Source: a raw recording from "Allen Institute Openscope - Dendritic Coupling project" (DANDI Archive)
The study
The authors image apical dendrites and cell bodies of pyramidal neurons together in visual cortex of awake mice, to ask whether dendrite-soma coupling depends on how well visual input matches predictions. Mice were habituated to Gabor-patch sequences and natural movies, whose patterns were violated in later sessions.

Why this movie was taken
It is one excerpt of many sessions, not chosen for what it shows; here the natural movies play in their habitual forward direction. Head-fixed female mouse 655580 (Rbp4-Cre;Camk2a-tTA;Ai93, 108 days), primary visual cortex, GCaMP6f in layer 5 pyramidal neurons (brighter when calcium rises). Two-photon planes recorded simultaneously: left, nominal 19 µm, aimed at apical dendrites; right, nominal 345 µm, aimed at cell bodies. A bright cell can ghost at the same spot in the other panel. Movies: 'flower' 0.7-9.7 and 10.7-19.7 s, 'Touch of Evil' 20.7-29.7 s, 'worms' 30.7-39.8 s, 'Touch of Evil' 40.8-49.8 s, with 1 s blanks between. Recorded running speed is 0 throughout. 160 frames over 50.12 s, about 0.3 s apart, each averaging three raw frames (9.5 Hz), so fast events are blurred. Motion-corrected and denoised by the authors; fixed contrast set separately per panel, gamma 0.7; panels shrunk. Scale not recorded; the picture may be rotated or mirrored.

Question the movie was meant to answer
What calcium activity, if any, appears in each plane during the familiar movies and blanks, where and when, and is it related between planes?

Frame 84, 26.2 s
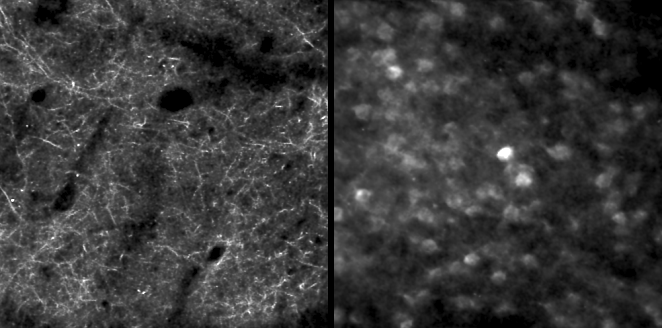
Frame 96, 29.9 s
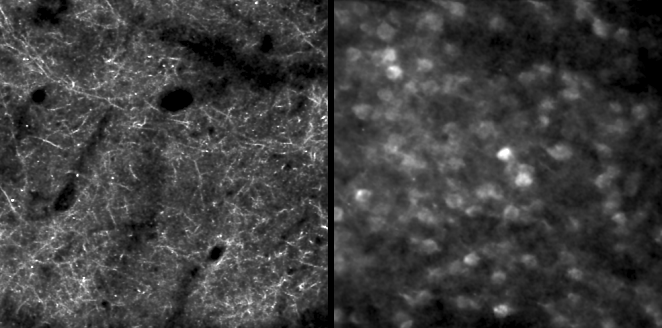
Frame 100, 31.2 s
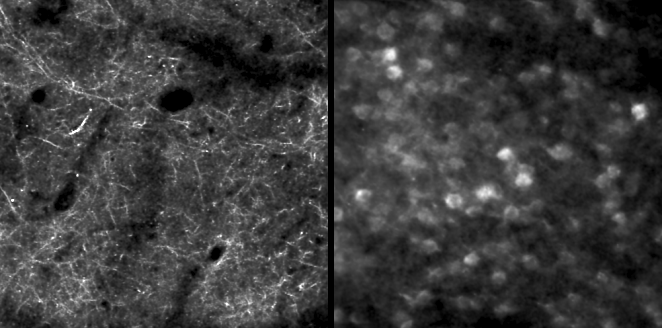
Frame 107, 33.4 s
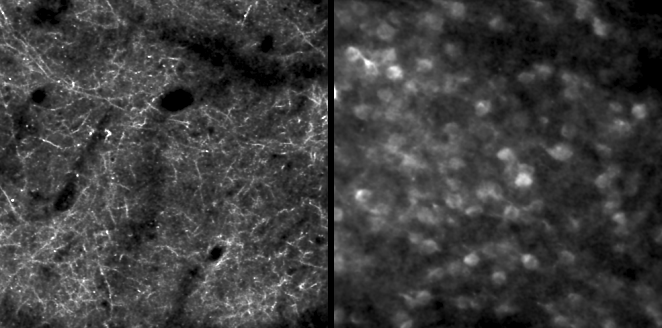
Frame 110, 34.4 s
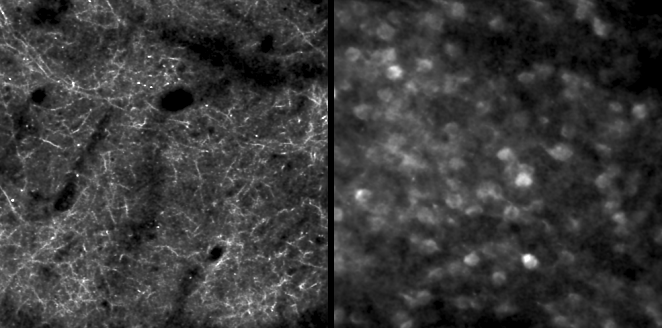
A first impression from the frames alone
The same tuft branches and the same middle soma are strongly active together in two separate events, with different bystander cells each time. Seen: both compartments flare at 24.3-24.6 s and again at 45.7-46.0 s. The notes record no other strong flare of either one (correlation 0.90; at most 0.36 when shifted). The other somata active at the two moments differ, so a shared population event is a weaker explanation. The second event comes about a second later in the same movie, so a fixed movie trigger is also weak. Inference: this is the best candidate here for one layer 5 neuron seen in both planes, with its tuft and soma recruited together. Only two events support it and no branch is traced.

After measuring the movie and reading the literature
One layer 5 neuron seen at both depths
In 3 of 3 strong flares, two in this movie and one in the same mouse six days later, one set of surface branches and one cell body about 0.3 mm deeper lit up together, so they very probably belong to one neuron, though nobody has traced the connection.

A layer 5 pyramidal neuron has its cell body deep in cortex and its tuft just under the surface. With dense labelling it is normally unknown which tuft belongs to which soma. The first reader proposed one match from two shared flares. The decisive tests, tracing in a volume stack and the full-session traces, cannot be run here, so identity stays an inference.

The coincidence is real. A forked branch in the upper left corner brightens at frames 78-79 and 146-148, and the middle soma in the same frames. It is the best of 94 deep ROIs and beats every circular shift (0.82 against at most 0.74); no other soma is active in both windows.

Two details need correcting. The soma is weak in the first event, about 28% of the second, while the tuft reaches about 87% in unsaturated pixels. The second event also adds branches dark in the first, probably a neighbouring arbor.

The strongest evidence is the day-114 movie of this mouse, which shows the same field. With positions fixed in advance, the forked branch reappears at frames 92-93 (spatial r 0.80-0.84) with the same soma, the best of 124 ROIs, now in a running animal seeing movies with reversed playback. So 3 of 3 strong tuft events are shared. Jointly over both days the soma is first of 93, and 9 of 23,409 paired shifts do as well.

Some measurements go against a tight bond. On day 114 the soma has two weak bumps without these branches (frames 38 and 79), and the small exclusive tuft region has minor rises without the soma; with it day-114 r falls to 0.62. Day 106 is untestable because the whole field brightens.

The processing could distort amplitudes and timing: three-frame averaging and denoising hide lags, and clipping flattens peaks. It would not create one branch shape and one distant soma together on two days. Motion is below 0.2 px and the soma leaves no ghost in the shallow panel. The excerpts are 50 s each, so unpaired strong events elsewhere are possible.

One neuron is about 87% likely. The soma at (87,216) joins 2 of 3 events but not the first, and fires without the tuft. A functional twin of an unseen cell remains possible. Mechanism is untested.

The biology is expected. Francioni et al. (PMC6974354) showed in awake V1 that nearly all tuft transients appear in the soma, while many small somatic ones fade before the tuft. What is left as new is one densely labelled pair, recovered from activity and re-found after six days; no paper from this dandiset was found.

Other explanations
Shared population event: unlikely (about 6%). Other somata differ. (87,216) joins event 2 and day-114 frame 93 (13 MAD), i.e. 2 of 3, but is silent in event 1 (1.6 MAD) and fires on day 114 without the tuft; its weaker-day r is 0.15.
Chance coincidence: about 2%, given the joint two-day test.
Tuft of another, unseen cell that is a close functional twin: about 5%; needs tracing.
Optical crosstalk: excluded for this pair. The structures lie about 160 px apart, and the shallow panel at the soma site stays at 0.008-0.015 (SD 0.010). In mouse 644972 several multi-event pairs do sit at the same spot, so ghosts are detectable.
Motion or focus: 0.15 px or less in plane; a depth change is not measurable but would not light one arbor and one soma.
Movie trigger: both events fall in 'Touch of Evil', at about 3.6 and 5.0 s, so not time-locked; a loose preference is untested.
Extra event-2 branches: a second arbor (favoured) or wider spread in the same one. On day 114 the soma is strong and these pixels stay dark (0 and 1.3 MAD), but no second soma is identified for them (p=0.14).

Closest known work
Nearest: PMC6974354 (Francioni et al., eLife 2019; opened in passages). Same: awake mouse V1 layer 5, soma and tuft of one neuron, widespread tuft transients, almost every tuft event present in the soma, coupling independent of visual stimulation and locomotion, about 40% of somatic events attenuated, mostly small ones. Differs: sparse labelling, z-stack reconstruction, mostly GCaMP6s. Left as new: one pair inferred from activity in dense labelling and re-found six days later.
PMC10860604 (opened): compartments not in the same neurons; calls for simultaneous multiplane imaging.
PMC10192216 (opened): matches ROIs across days within a compartment; no soma-tuft match in passages read.
PMC13537764 (opened): frontal L5 tufts and somata; notes independent hemi-trees; no soma-tuft pairing in passages read.
PMC7001879, PMC11677229: abstract openings only.

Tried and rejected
Tuft extent growing with soma strength looked true in the main movie but failed on day 114, where the soma is strong and the extra branches dark.
Day-114 frames 78-79 first looked like a fourth joint event. The lit arbor differs (spatial r 0.32) and branch pixels exclusive to the event-1 arbor stay below 5 MAD, while the soma has a weak bump of its own: now counted as a soma bump without this tuft. I had first put it down to spill-over.
Day-106 frames 10-12: both sites rise with the whole field; not counted.
Tuft leading soma in event 2: 0.3 s averaging, denoising and clipping prevent a claim.
Soma for the extra branches: no match beats the shift null (p=0.14).
Other pairs: 5 of 23 shallow clusters in the main movie match a deep ROI at p<0.02, so this pair is not the only candidate; the others were not followed.
A min-z peak search returned nothing because of zero-MAD pixels and was replaced by ROI z-scores. One script failed and was redone.

